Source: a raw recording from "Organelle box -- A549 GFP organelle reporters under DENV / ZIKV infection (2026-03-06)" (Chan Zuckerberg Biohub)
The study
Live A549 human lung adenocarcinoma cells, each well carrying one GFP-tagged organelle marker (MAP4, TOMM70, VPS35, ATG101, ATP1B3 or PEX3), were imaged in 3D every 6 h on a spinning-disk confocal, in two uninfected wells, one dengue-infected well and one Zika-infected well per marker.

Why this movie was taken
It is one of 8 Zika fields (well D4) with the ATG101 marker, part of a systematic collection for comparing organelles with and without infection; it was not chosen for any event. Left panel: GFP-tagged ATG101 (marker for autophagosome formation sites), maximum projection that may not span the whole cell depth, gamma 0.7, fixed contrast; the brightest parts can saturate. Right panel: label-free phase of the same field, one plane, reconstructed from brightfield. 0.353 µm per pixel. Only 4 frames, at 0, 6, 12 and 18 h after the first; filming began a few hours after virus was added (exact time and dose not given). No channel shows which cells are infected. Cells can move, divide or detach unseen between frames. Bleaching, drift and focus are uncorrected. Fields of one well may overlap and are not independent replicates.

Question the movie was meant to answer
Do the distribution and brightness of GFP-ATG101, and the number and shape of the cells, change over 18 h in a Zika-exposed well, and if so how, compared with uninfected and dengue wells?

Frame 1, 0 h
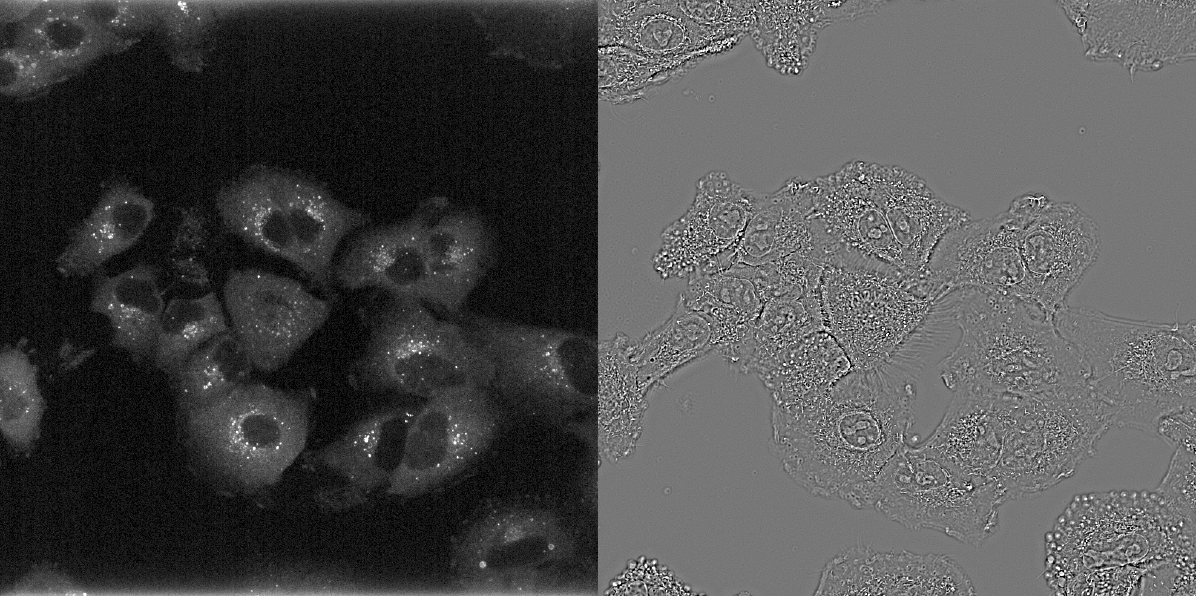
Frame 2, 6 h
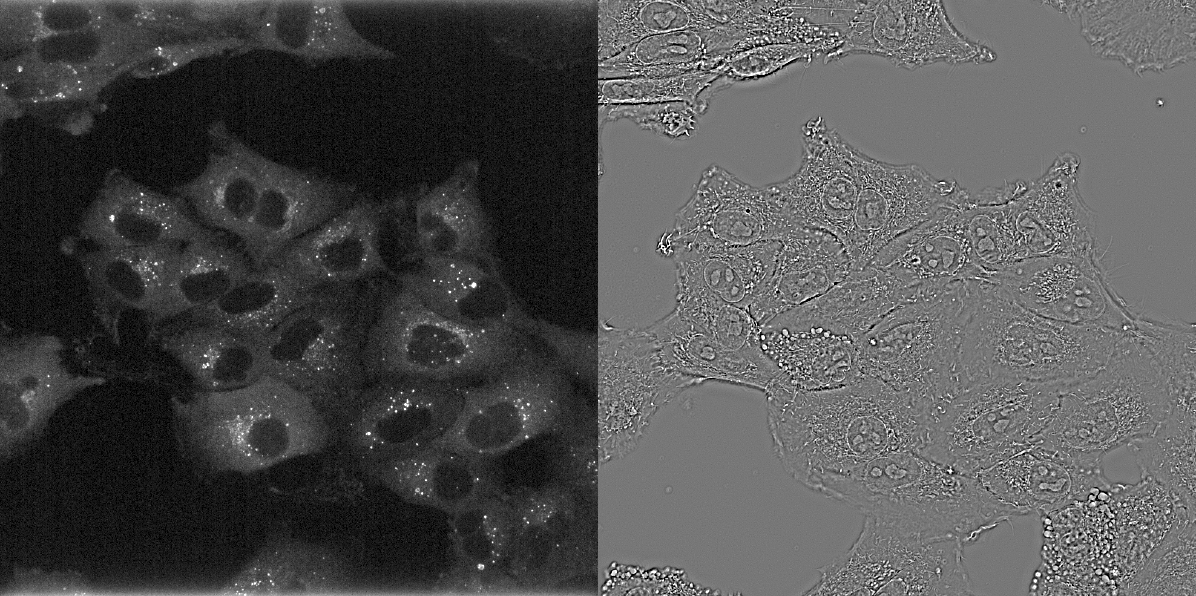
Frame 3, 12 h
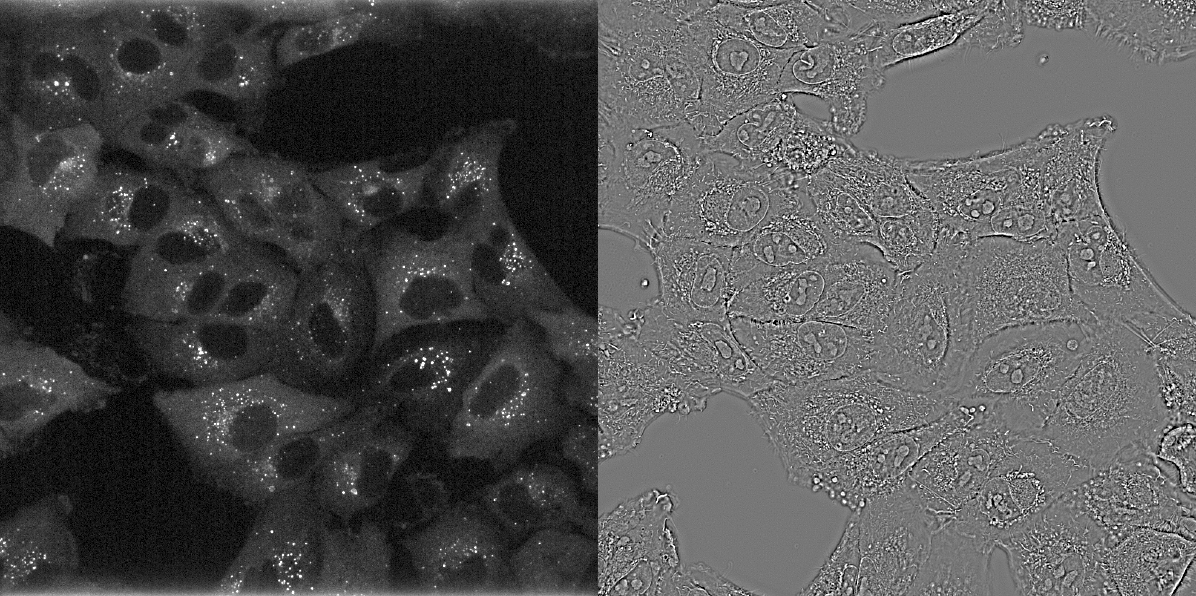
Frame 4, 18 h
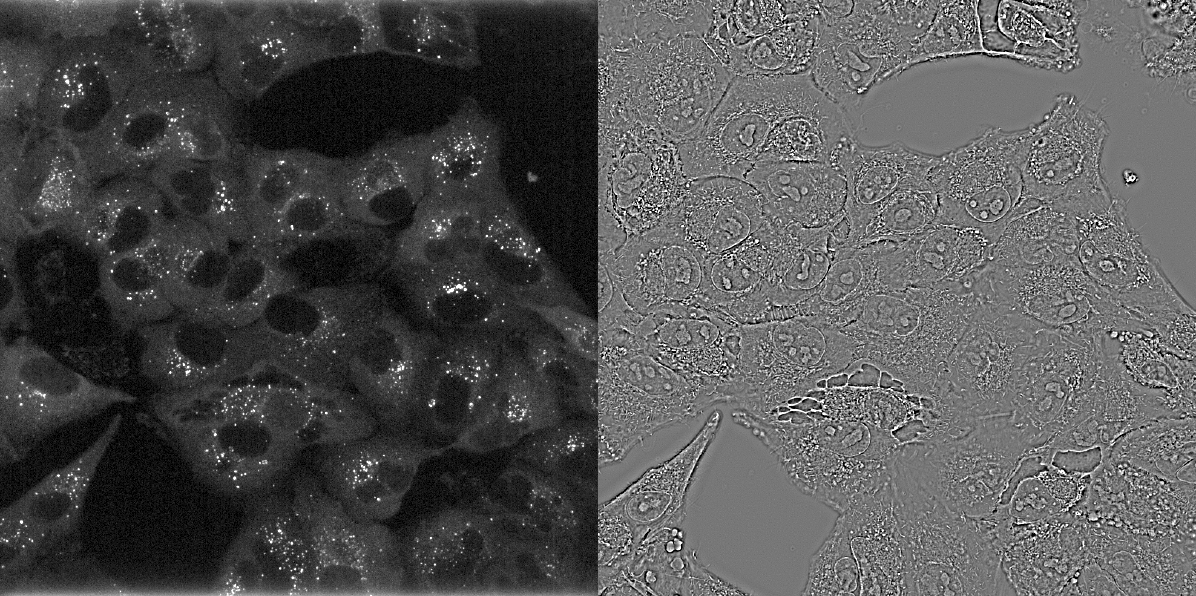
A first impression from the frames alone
Clear polygonal honeycomb appears within 6 h around the organelle-rich zone of one cell. The frames show sharply bounded, clear, packed compartments at 18 h and none there at 12 h. ATG101-bearing cytoplasm lies on both sides of them and the signal drops inside them. The cell stays spread, with many puncta and an outlined nucleus, so it is not simply collapsing. Zika is known to swell ER into vacuoles in other cells. An arc of vacuoles bordering the puncta zone would fit, but macropinosomes, swollen endosomes, or a retracting cell that leaves strands over its neighbour are alternatives. The earlier notes record a comparable honeycomb in one other Zika field and none in three uninfected fields and one dengue field. The link to virus is inference, because no infected cell is identified.

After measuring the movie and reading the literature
Clear honeycomb rings a cell body by 18 h
In two Zika-exposed fields of one well, one cell each (2 cells) was ringed at 18 h by clear compartments with thin walls; whether these are gaps left by a cell pulling inwards or vacuoles inside it, and whether the virus matters, is untested.

The tests that would decide the cause (depth, intermediate frames, membrane or ER marker, viral antigen) cannot be run on these movies. What follows is what is seen.

At 18 h a group of about a dozen clear compartments with sharp, shared walls appears around one cell body at the lower edge of the island. At 12 h the place held smooth, GFP-bearing cytoplasm. In all I found 2 such cells, one in each of 2 Zika fields, at 18 h only. I saw none in three uninfected fields or one dengue field, except one compartment in the dengue field cut by the frame edge, which cannot be scored. Scoring was by eye, not blind, and three detectors were unusable. Both positive fields share a well, so this does not establish a viral effect.

The first reader's description needs two corrections. Two cells overlap here, and the outlined nucleus is probably that of a neighbour that moved about 20 µm. The honeycomb surrounds the other cell, the one with the paler nucleus, on its left, top, right and lower right.

GFP fell in 13 of 14 seeded regions to 0.042-0.095; the one that rose is badly segmented. Open medium reads 0.019-0.021, with single pixels up to about 0.045 at the 90th percentile. So most compartments are not at medium level. The projection can create this by adding an overlapping neighbour's cytoplasm, and it cannot tell open space from a closed vacuole. It did not create the compartments, because the one-plane phase image shows the same walls.

My leading reading, at about 0.42, is that the outer cytoplasm drew back while the margin stayed attached. The spaces are peripheral, the walls run from body to rim, the outer edge lies near the 12 h outline, and two other bodies in the frame sit in larger clear spaces crossed by strands. Against it, the granular zone hardly shrank, the walls are closed and foam-like, the top rim moved 4-5 µm outward, and contracted cells in uninfected fields show fine fibres instead. Vacuoles inside the cell are nearly as likely (0.35), and pockets between overlapping cells less so (0.15).

The nearest paper opened is a review of ER-derived vacuoles in Zika-infected cells (PMC6971992). What is left as new is only the ring arrangement outside the granular zone, in 2 cells. The archive has no paper.

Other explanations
1. Large vacuoles inside the cell, about 0.35 in all: swollen endosomes or macropinosomes 0.2, Zika-type ER vacuoles 0.15. FOR: closed shared walls, residual GFP, a GFP-bearing outer rim, outward shift of the top rim, little change in the granular zone; 2 of 2 Zika fields. AGAINST: none in the perinuclear granular zone; spoke-like walls; no infection, ER or membrane marker.
2. Fluid pockets between overlapping cells, or a cell partly enclosed by another, about 0.15. FOR: two nuclei and overlapping cytoplasm here; two crescent-bordered round bodies in ZIKV_3 at 18 h. AGAINST: many septa instead of one crescent; no host membrane visible.
3. Holes opened through a thin margin, about 0.05. FOR: clear windows. AGAINST: polygonal packing; most compartments above medium level.
4. Image artefact, below 0.03. The GFP panel independently shows dark compartments at the same positions.
Virus against crowding or chance: 2 of 2 Zika fields and 0 of 4 others, but one Zika well, fields not independent, and one unscorable dengue structure. No viral effect is established.

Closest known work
Nearest opened: PMC6971992 (passages), a review summarising Monel et al. 2017: time-lapse and electron microscopy of extensive ER-derived vacuoles and paraptosis-like death in Zika-infected cells. Same: large clear compartments after Zika exposure. Differs: ER origin and infection were shown there; here neither is, and the compartments lie outside the granular zone. Left as new: only the peripheral ring arrangement, in 2 cells. The Monel paper was not opened.
Abstract only, not opened: PMC9555206, Zika-induced vacuoles in neural progenitors; PMC5862898, carcinoma cells linked by thin membrane tethers, like the strands of the leading reading; PMC10907354, entosis, like rival 2; PMC5490010, tunnels through endothelial cells, like rival 3.

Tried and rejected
Two automatic searches missed the visible honeycomb, so their zeros do not count. A ridge-based one gave 11 and 10 hits at 18 h in the Zika fields, 1-6 at 18 h in the control and dengue fields and up to 8 in an uninfected field at 12 h; many hits are nuclei or texture, so it is not used as evidence either way. Fixed disks overlapped walls; the watershed failed on several compartments, so no total area is given. A search for polygonal holes in cells returned mostly materials papers. ZIKV_5 could not be opened after the limit was reached. My own earlier wording that the body had shrunk is withdrawn: the 12 h granular zone was nearly as large.

